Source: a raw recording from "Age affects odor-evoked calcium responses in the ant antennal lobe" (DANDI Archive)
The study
The authors image odour-evoked calcium signals in the antennal lobe of living clonal raider ants (Ooceraea biroi), asking whether odour coding differs between young, nurse-like ants (about two weeks old) and older, forager-like ants (about two months old). Ants received five general odorants or two alarm pheromones at 3% or 48%, or paraffin oil solvent.

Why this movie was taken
It is one of many trials in that comparison, not chosen for what it shows. A 20-day-old worker (young group) received 48% 4-methyl-3-heptanol, an alarm pheromone, triggered from 2.4 to 7.4 s. GCaMP6s in Orco-positive olfactory sensory neurons reports calcium in their axons in the glomeruli. Right antennal lobe, two-photon; up lateral, right anterior, though the picture may be rotated or mirrored. Top: mean of 4 planes 25-70 µm deep; bottom: 85-130 µm. Left: fluorescence; right: dF/F against the first 3 volumes (dark grey no change, brighter a rise, black a fall). 40 volumes, 1.21 s apart, 0-47.18 s; 0.385 µm per pixel. Only 8 of 33 planes are used, so some glomeruli are missed. Planes are aligned in x and y only; depth shifts can cause flicker or mottling, and bleaching slow dimming.

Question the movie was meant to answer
Does calcium in the antennal lobe change around the odour presentation, and if so where, when and for how long?

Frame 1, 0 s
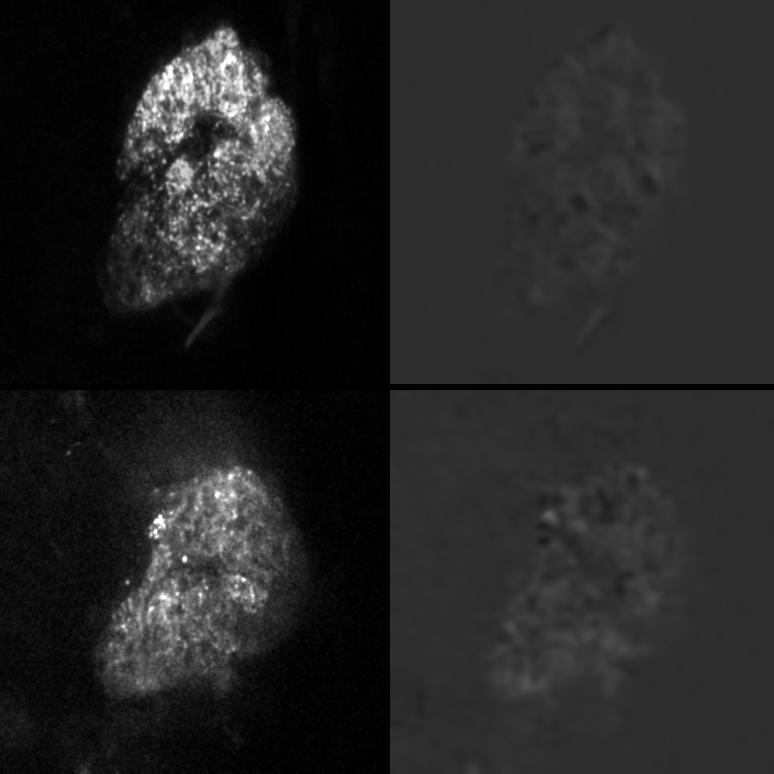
The right antennal lobe is the first relay for smell in this ant's brain. Olfactory sensory neurons send axons from the antenna into its glomeruli, where axons from neurons with the same odorant receptor generally converge and contact projection neurons and local interneurons. Each receptor works with Orco as a cation channel, so odour binding depolarises the neuron; spikes then open calcium channels in its terminals, driving transmitter release. GCaMP6s reports that calcium, so this movie follows the input to the lobe, not its output. The alarm pheromone, due at 2.4 s, will test which glomeruli receive that input. In earlier work on this species, alarm pheromones activated only a few glomeruli.

The axons are now at rest, before odour. GCaMP6s fluorescence already outlines densely packed, speckled terminals at both depths, reflecting indicator amount and resting calcium rather than a response. A darker core in the shallow planes is poor in labelled terminals, and a thin labelled strand at the medial margin is probably an axon bundle. The dF/F is nearly flat. The deep planes are faintly raised medially, and a small bright-dark patch sits beside bright granules at the posterior edge; slight tissue movement explains this better than a glomerulus firing.

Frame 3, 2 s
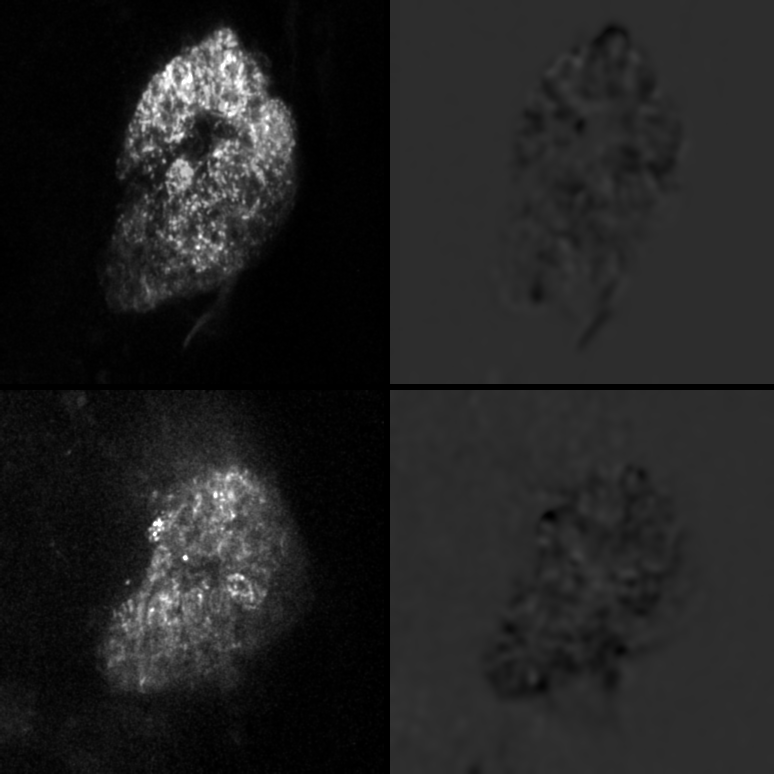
The sensory axons are still at rest: no glomerulus shows a calcium rise as the odour trigger arrives. This is expected, because the vapour must still travel to the antenna, dissolve in the sensillum fluid and open receptor-Orco channels before spikes reach the lobe.

The weak medial rise in the deep planes at 0 s has become a faint dip, and the lateral tip brightened at 1 s and then dimmed. The strand at the medial margin dims at the same time. Such small, reversing shifts across many glomeruli at once suggest the brain moved slightly in depth, rather than inhibition of the terminals. Because these volumes also form the baseline, a high first volume makes a later one look low.

In the deep planes, the terminals of one anterior glomerulus keep the ring they showed at 0 s, so this is its resting architecture and not a response. A ring is expected if sensory axons fill mainly the glomerular rim; in honeybees their branches are mostly restricted to the outer regions of glomeruli (PMC4148592).

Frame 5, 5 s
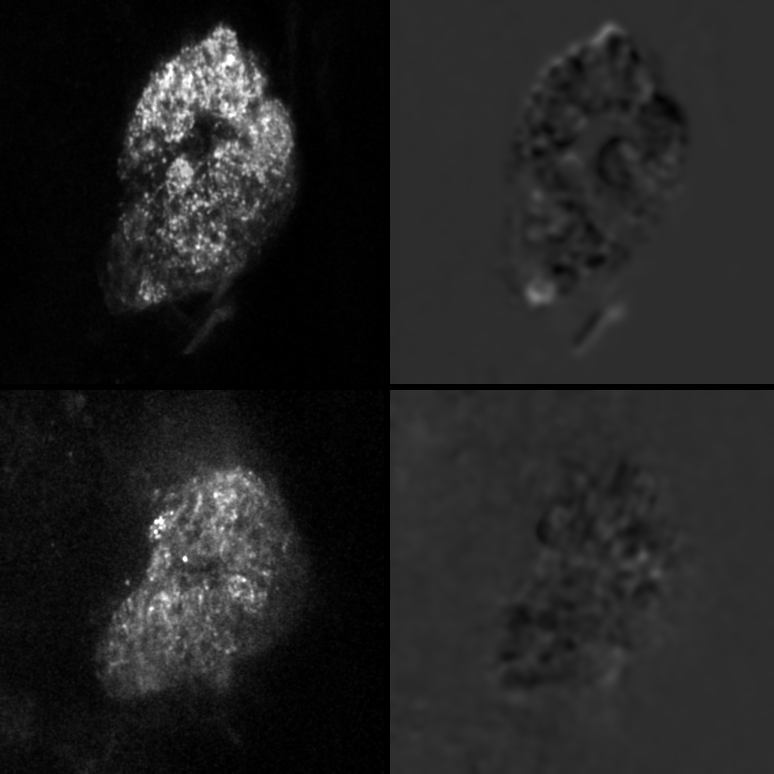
A small group of sensory axons at the posterior-medial edge of the shallow lobe brightens, but this is more likely a spontaneous or movement-related swing than a response to the alarm pheromone. Their terminals rise about a third above baseline by 4 s and 40% by 5 s, filling a compact patch about 12 µm across, the size of one glomerulus. The fluorescence shows a granular cluster in the same place, so axons sharing one receptor could be firing together.

The timing, about one volume after the trigger, would suit an odour response. However, in other trials of this same ant the same cluster swings up or down by about 20% before any odour arrives.

The brain also moved, so a depth shift bringing the cluster into focus is a real alternative. The medial strand has changed shape with paired bright and dark edges, and the lateral tip and core show similar crescents. The movement could be the ant reacting to the odour, but that is a guess. The dark mottling elsewhere is therefore not evidence of inhibition. Deep planes show only weak mottling, no convincing response. If the patch outlasts the shift and fades after the odour ends, calcium evoked by the odour is the better explanation.

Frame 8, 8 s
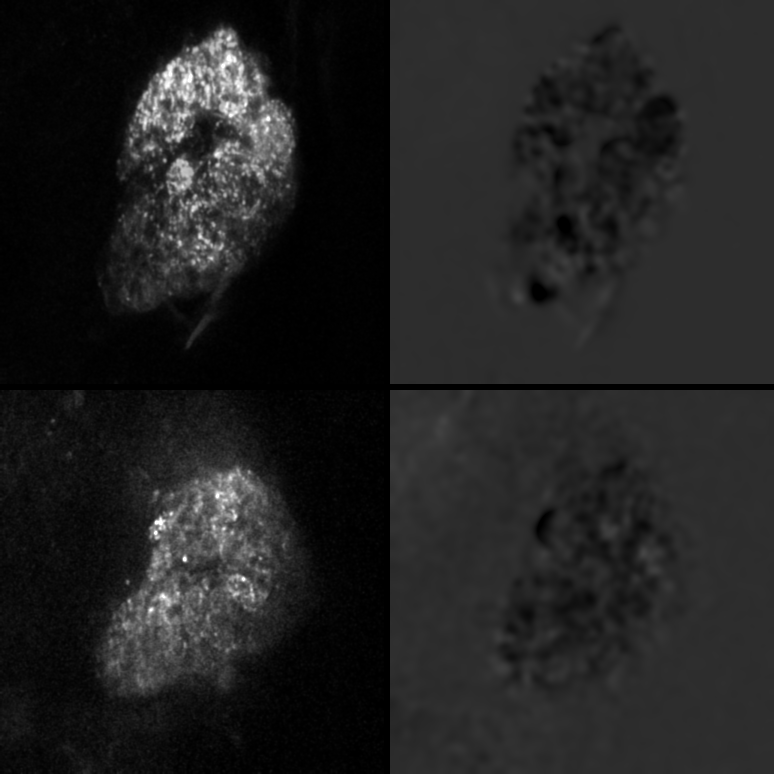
The posterior-medial sensory axons do not sustain the rise seen at 5 s. Their patch falls from about 40% above baseline to 27% below it by 6 s, while the odour is still on, then is only faintly low at 7 s and strongly low at 8 s, just after odour offset; the granular cluster of terminals has faded too. GCaMP6s usually releases calcium too slowly for so sharp a reversal within one volume, and an odour response should not end below rest during the odour. The brief rise is therefore poor evidence that the pheromone drove these axons.

Movement remains a good explanation: a small bright edge flanks the dark patch, and other shallow dark patches deepen at 8 s. But the medial strand is still displaced at 6 s and nearly back by 7 s, so its shift does not track the patch. The axons could instead be fluctuating spontaneously, or be suppressed by local GABAergic interneurons after firing; both are guesses.

No other glomerulus shows a convincing rise. Deep planes keep mottling, with a dark crescent beside the posterior bright granules that suggests displacement.

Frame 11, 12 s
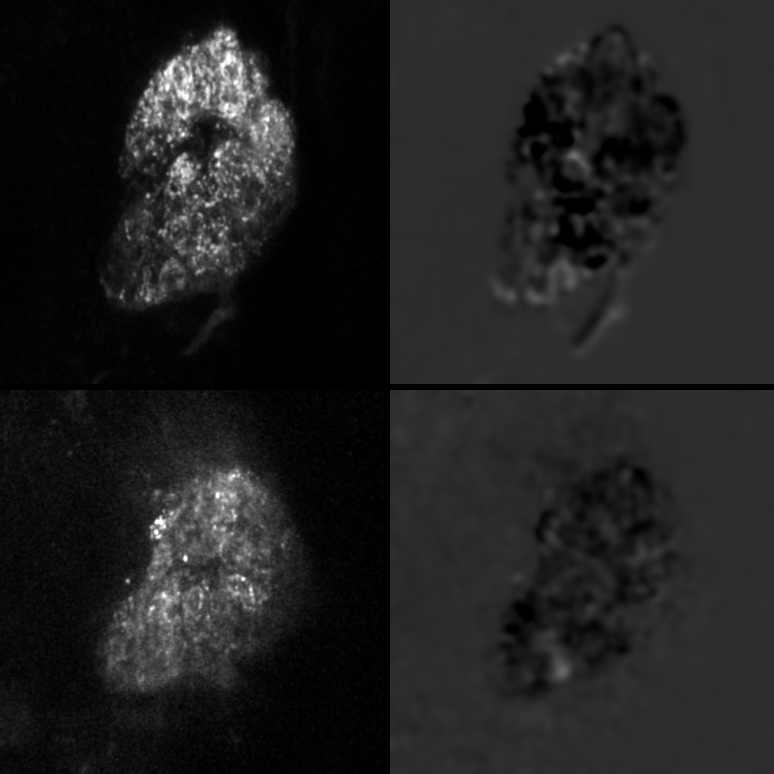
A single group of sensory axons at the medial edge of the lobe has probably responded to the alarm pheromone. Its terminals brighten at 10 s by about 35% in a compact patch about 13 µm across, reach 45% at 11 s and remain raised at 12 s. This patch lies just anterior to the one that went dark at 8 s, so it looks like a neighbouring glomerulus. By 11 s a rise of similar strength appears at the matching place in the deep planes, as if the glomerulus spans both depths. The medial strand is nearly back in place at 11 s, which favours calcium over displacement, though a dark lateral rim shows the tissue is not fully still.

The onset comes about 7 s after the trigger and 2 s after the odour ended. Chance firing explains it poorly: in another trial of this ant with the same pheromone, the same glomerulus rises at the same time and at both depths, but it does not do so with ethylpyrazine. Delays of about 4-6 s also occur in other trials, so slow vapour delivery is probably part of it; a receptor that needs more vapour to build up is a guess.

At 12 s the brain moves strongly: the strand bends, the bright central cluster loses its outline, and dark blotches spread. Those blotches are not evidence of inhibition, and the small bright arcs beside the patch are probably displacement too. The lobe's posterior-medial corner also starts to brighten, but that corner brightens with either odour, so it is not specific to the pheromone.

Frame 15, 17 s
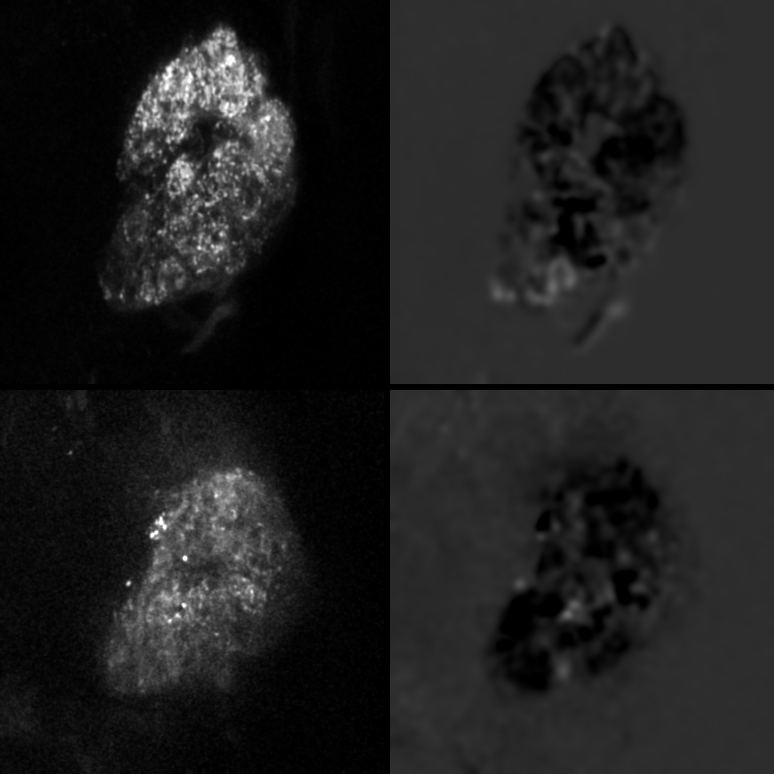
The sensory axons of the medial glomerulus are still holding raised calcium, now about 7 s after their rise began and 10 s after odour offset. Their shallow patch is brightest at 13-15 s, about 80% above baseline. At 13 s the lobe is still strongly mottled, but at 15 s the mottling eases and the medial strand is nearly back in place while the patch stays just as bright, so displacement alone explains it poorly. A deep rise persists at the matching place and weakens by 16-17 s. GCaMP6s decays over seconds, so this long plateau suggests continued firing, perhaps because pheromone lingers around the antenna. Responding glomeruli in other trials, with either odour and in other ants, also stay raised for more than 10 s, and fly olfactory neurons keep firing after strong odour pulses (PMC4994068).

At 16-17 s the strand shifts again and the shallow patch becomes a weaker ring, so calcium decay cannot be separated from the plane cutting the glomerulus differently. In the deep planes, the anterior ring of terminals blurs, small granules appear centrally, and dark areas spread, all pointing to a depth shift rather than widespread inhibition or a new response.

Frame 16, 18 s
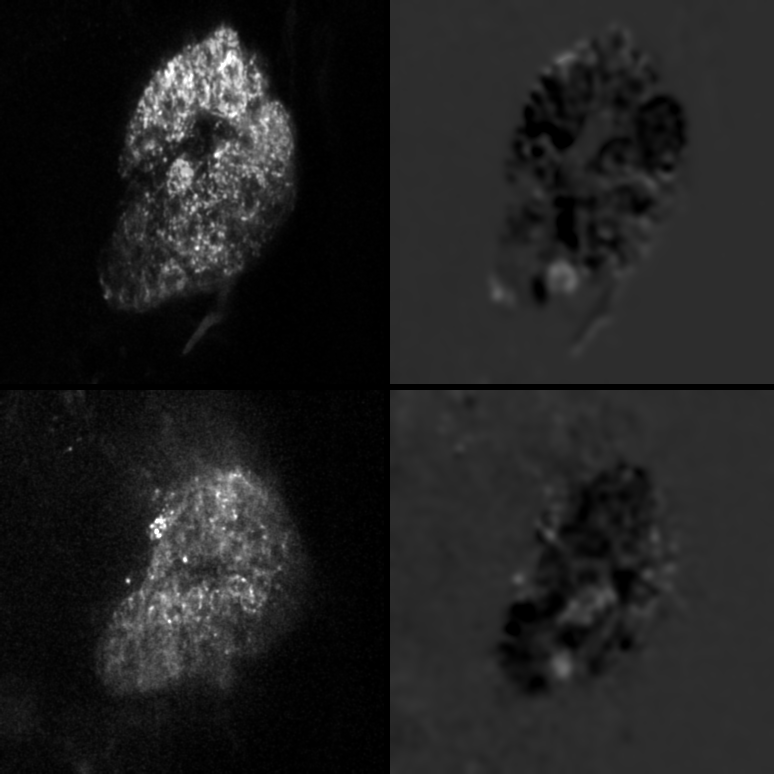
The sensory axons of the medial glomerulus still hold raised calcium, about 11 s after odour offset. As the medial strand settles nearly back into place, their shallow patch fills out from a broken ring to a whole rounded patch, back to about 45% above baseline, and the matching deep patch recovers to about 40%. The weakening at 17 s was therefore probably the plane cutting the glomerulus differently, not calcium decay. A rise that returns at both depths when the tissue settles supports one glomerulus with continued input. The same glomerulus is also raised at this time after the same pheromone in another trial of this ant, which supports a link to the odour.

The neighbouring posterior patch is dark again, as at 8 s, while a bright spot persists at the lobe's posterior-medial corner; neither is clearly a response. In the deep planes, a broader central rise coincides with the terminals there changing their pattern and coming into sharper view, so a depth shift explains it better than new firing. A rounded anterior shallow glomerulus stays dark, but only a few per cent more than the lobe as a whole, so this does not establish inhibition.

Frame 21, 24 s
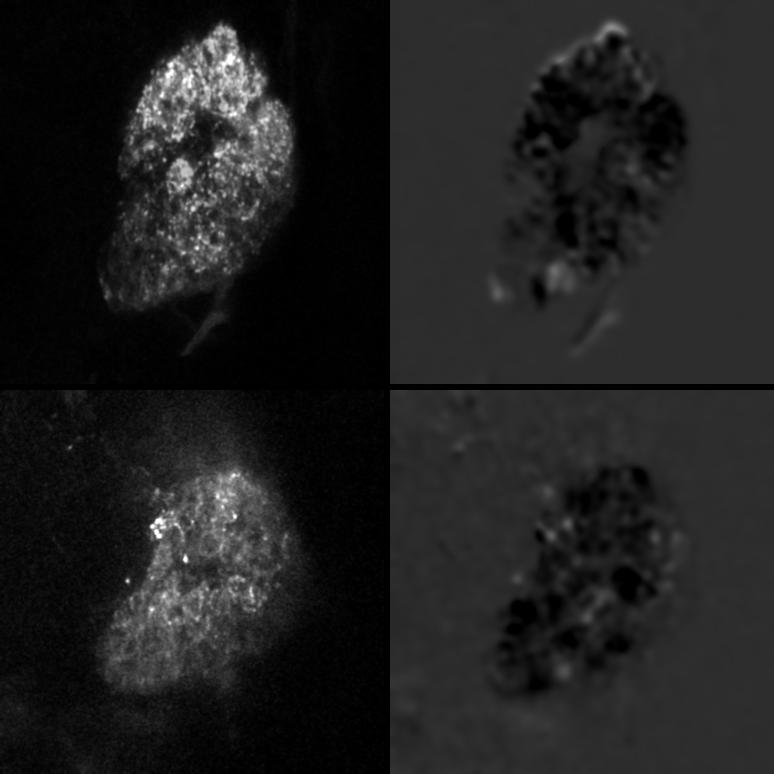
The sensory axons of the medial glomerulus keep their raised calcium until about 22 s and may then be starting to lose it, 12-15 s after it first appeared. The shallow part strengthens again to about 70% above baseline at 21-22 s, then drops to 30-45% and looks broken at 23-24 s. The deep part holds at about 40% until 21 s, drops sharply at 22 s and stays faint. Falling input would do this: as firing slows, pumps and exchangers clear calcium from the terminals and GCaMP6s dims over seconds.

However, the two parts do not fall together, and the brain shifts again from 22 s, shown by a bright rim at the lateral tip and a changed medial strand. The plane may simply be leaving the glomerulus, as probably happened at 17 s. Recovery once the tissue settles would favour movement; a continued fade would favour decay.

The deep central rise also thins, fitting its earlier reading as a depth shift. The anterior shallow glomerulus is about 20% below baseline, only slightly more than the lobe's general 13-15% loss, and it also darkens when this ant smells ethylpyrazine. Bleaching or displacement explains that better than suppression by the pheromone.

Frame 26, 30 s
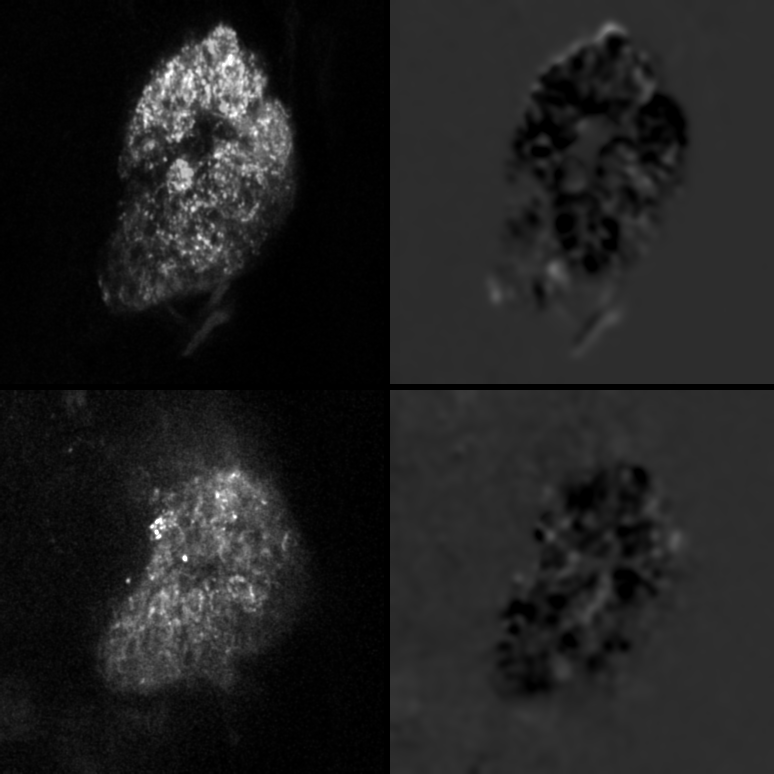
The sensory axons of the medial glomerulus are probably losing their raised calcium, although movement still blurs the timing. At 27 s the medial strand comes nearly back into place and the shallow patch re-forms as a compact, rounded patch, so the dulling at 22-24 s was at least partly the plane leaving the glomerulus. The terminals therefore still held some calcium about 20 s after odour offset, roughly 40% above baseline against 80% at the peak. The deep patch, however, brightens only briefly at 25 s and is faint at 27 s, whereas it was clear when the tissue settled at 18 s. That mismatch fits slowing input and calcium clearance, but a different resting depth could also cause it.

From 28 s the strand shifts again and the shallow patch becomes smaller and broken, yet on average its terminals stay 25-40% above baseline through 30 s. Calcium has fallen but not cleared, and the change of shape cannot be read as pure decay.

The anterior shallow glomerulus stays 20-25% below baseline throughout. It darkens much the same way when this ant smells ethylpyrazine, so the pheromone need not have suppressed it. No other glomerulus shows a convincing new rise.

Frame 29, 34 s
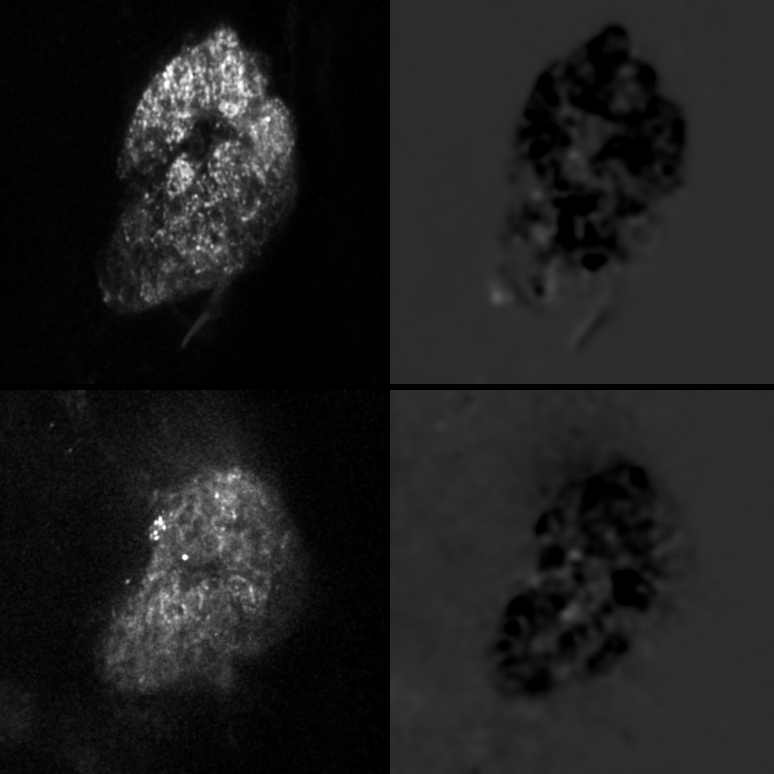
The sensory axons of the medial glomerulus have now probably lost most of their raised calcium, about 20-24 s after it first appeared. The shallow patch weakens from 30 to 31 s and is only a faint trace at 33 s, although the medial strand is then nearly back in place. At 18 and 27 s, similar settling restored a compact disc; its failure to return now strengthens the case for falling input and calcium clearance. The deep part shows no clear recovery either. A changed resting depth could still hide some remaining signal.

At 34 s the brain moves again: the central cluster of terminals stretches, the strand shifts and dark areas merge at both depths. That abrupt, widespread drop is too unselective to read as inhibition. The neighbouring posterior patch darkens at 31-33 s and then lightens, again without a clear link to the odour. The spot at the posterior-medial corner stays bright throughout, so it does not share the medial glomerulus's decline. No other glomerulus shows a convincing rise.

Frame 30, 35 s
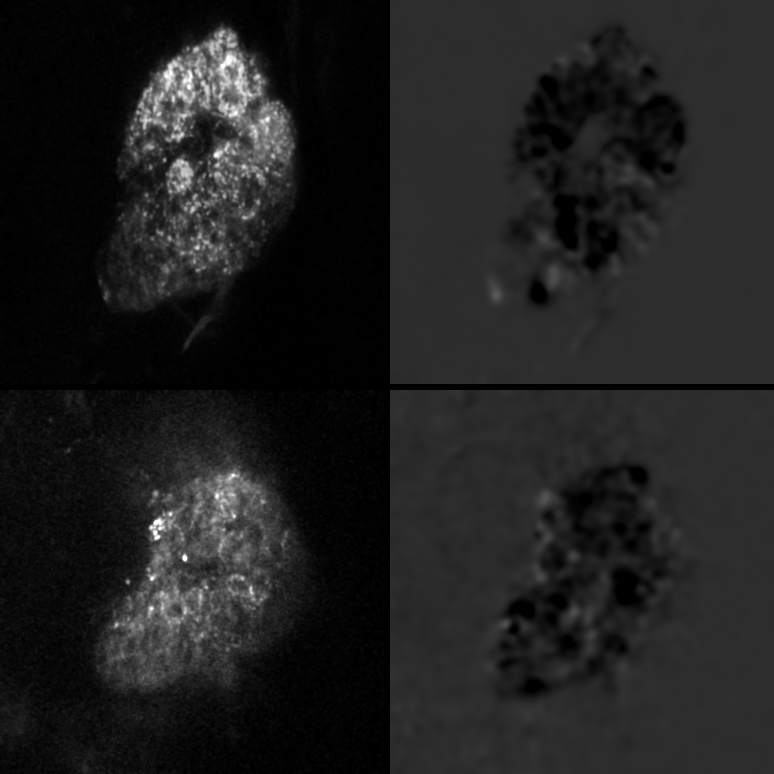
The lobe is settling again, and the sensory axons of the medial glomerulus regain only a small part of their signal. The medial strand is almost back in place, the central cluster of terminals recovers its rounded outline, and much of the lateral and central darkening lifts within one volume. That rapid, shared recovery supports movement, not inhibition, as the cause of the drop at 34 s. Yet the medial glomerulus shows just a small, weak remnant, far from the compact disc seen at 18 and 27 s, so its terminals have probably cleared most of their calcium.

The neighbouring posterior patch turns sharply dark again. It has done this repeatedly, so a link to the odour remains unlikely; a shifting plane or fluctuating resting activity could explain it.

In the deep planes, bright granules reappear along the posterior edge with faint dF/F rises, fitting a return into focus. One anterior deep glomerulus stays dark through this partial settling; lasting displacement, bleaching or reduced resting calcium are all possible.

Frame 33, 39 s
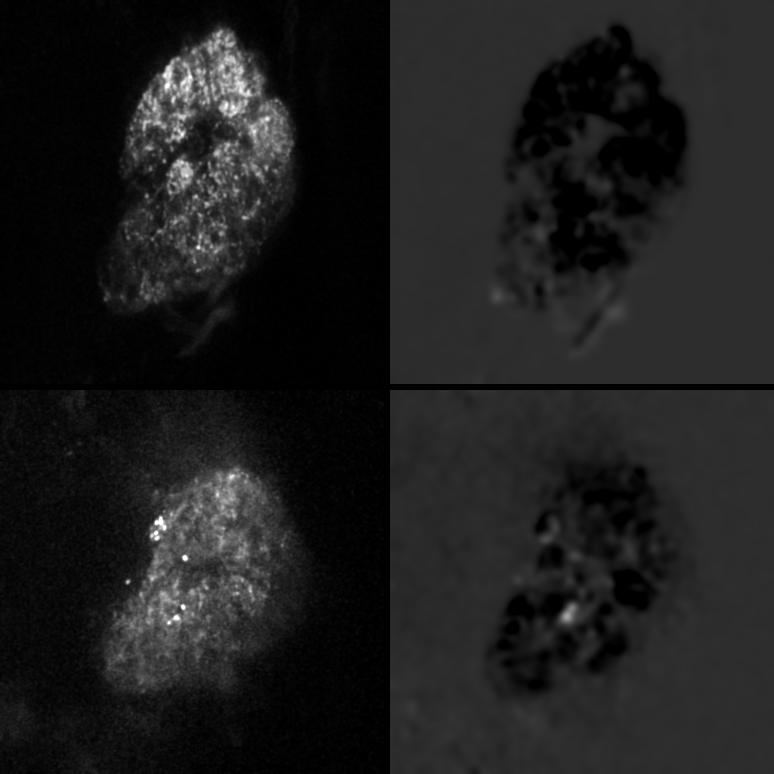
The sensory axons of the medial glomerulus stay close to rest, and no other glomerulus shows a convincing new response. At 38 s the medial strand is again nearly in place, yet the shallow patch is only a weak trace, which supports the earlier reading that its terminals have cleared most of their calcium. Some residual signal could still be hidden by a changed resting depth.

At 39 s the brain shifts again: the strand moves and gains paired bright and dark edges, while most of the shallow lobe darkens within one volume. So fast and unselective a drop fits displacement better than inhibition. The central rise in the deep planes sharpens as a few compact granules appear there, as at 17 s, so they have probably moved into focus rather than a glomerulus firing.

The anterior deep glomerulus stays dark whether the tissue settles or shifts. Brief movement alone therefore explains it poorly, but lasting drift, bleaching and lowered resting calcium remain possible.

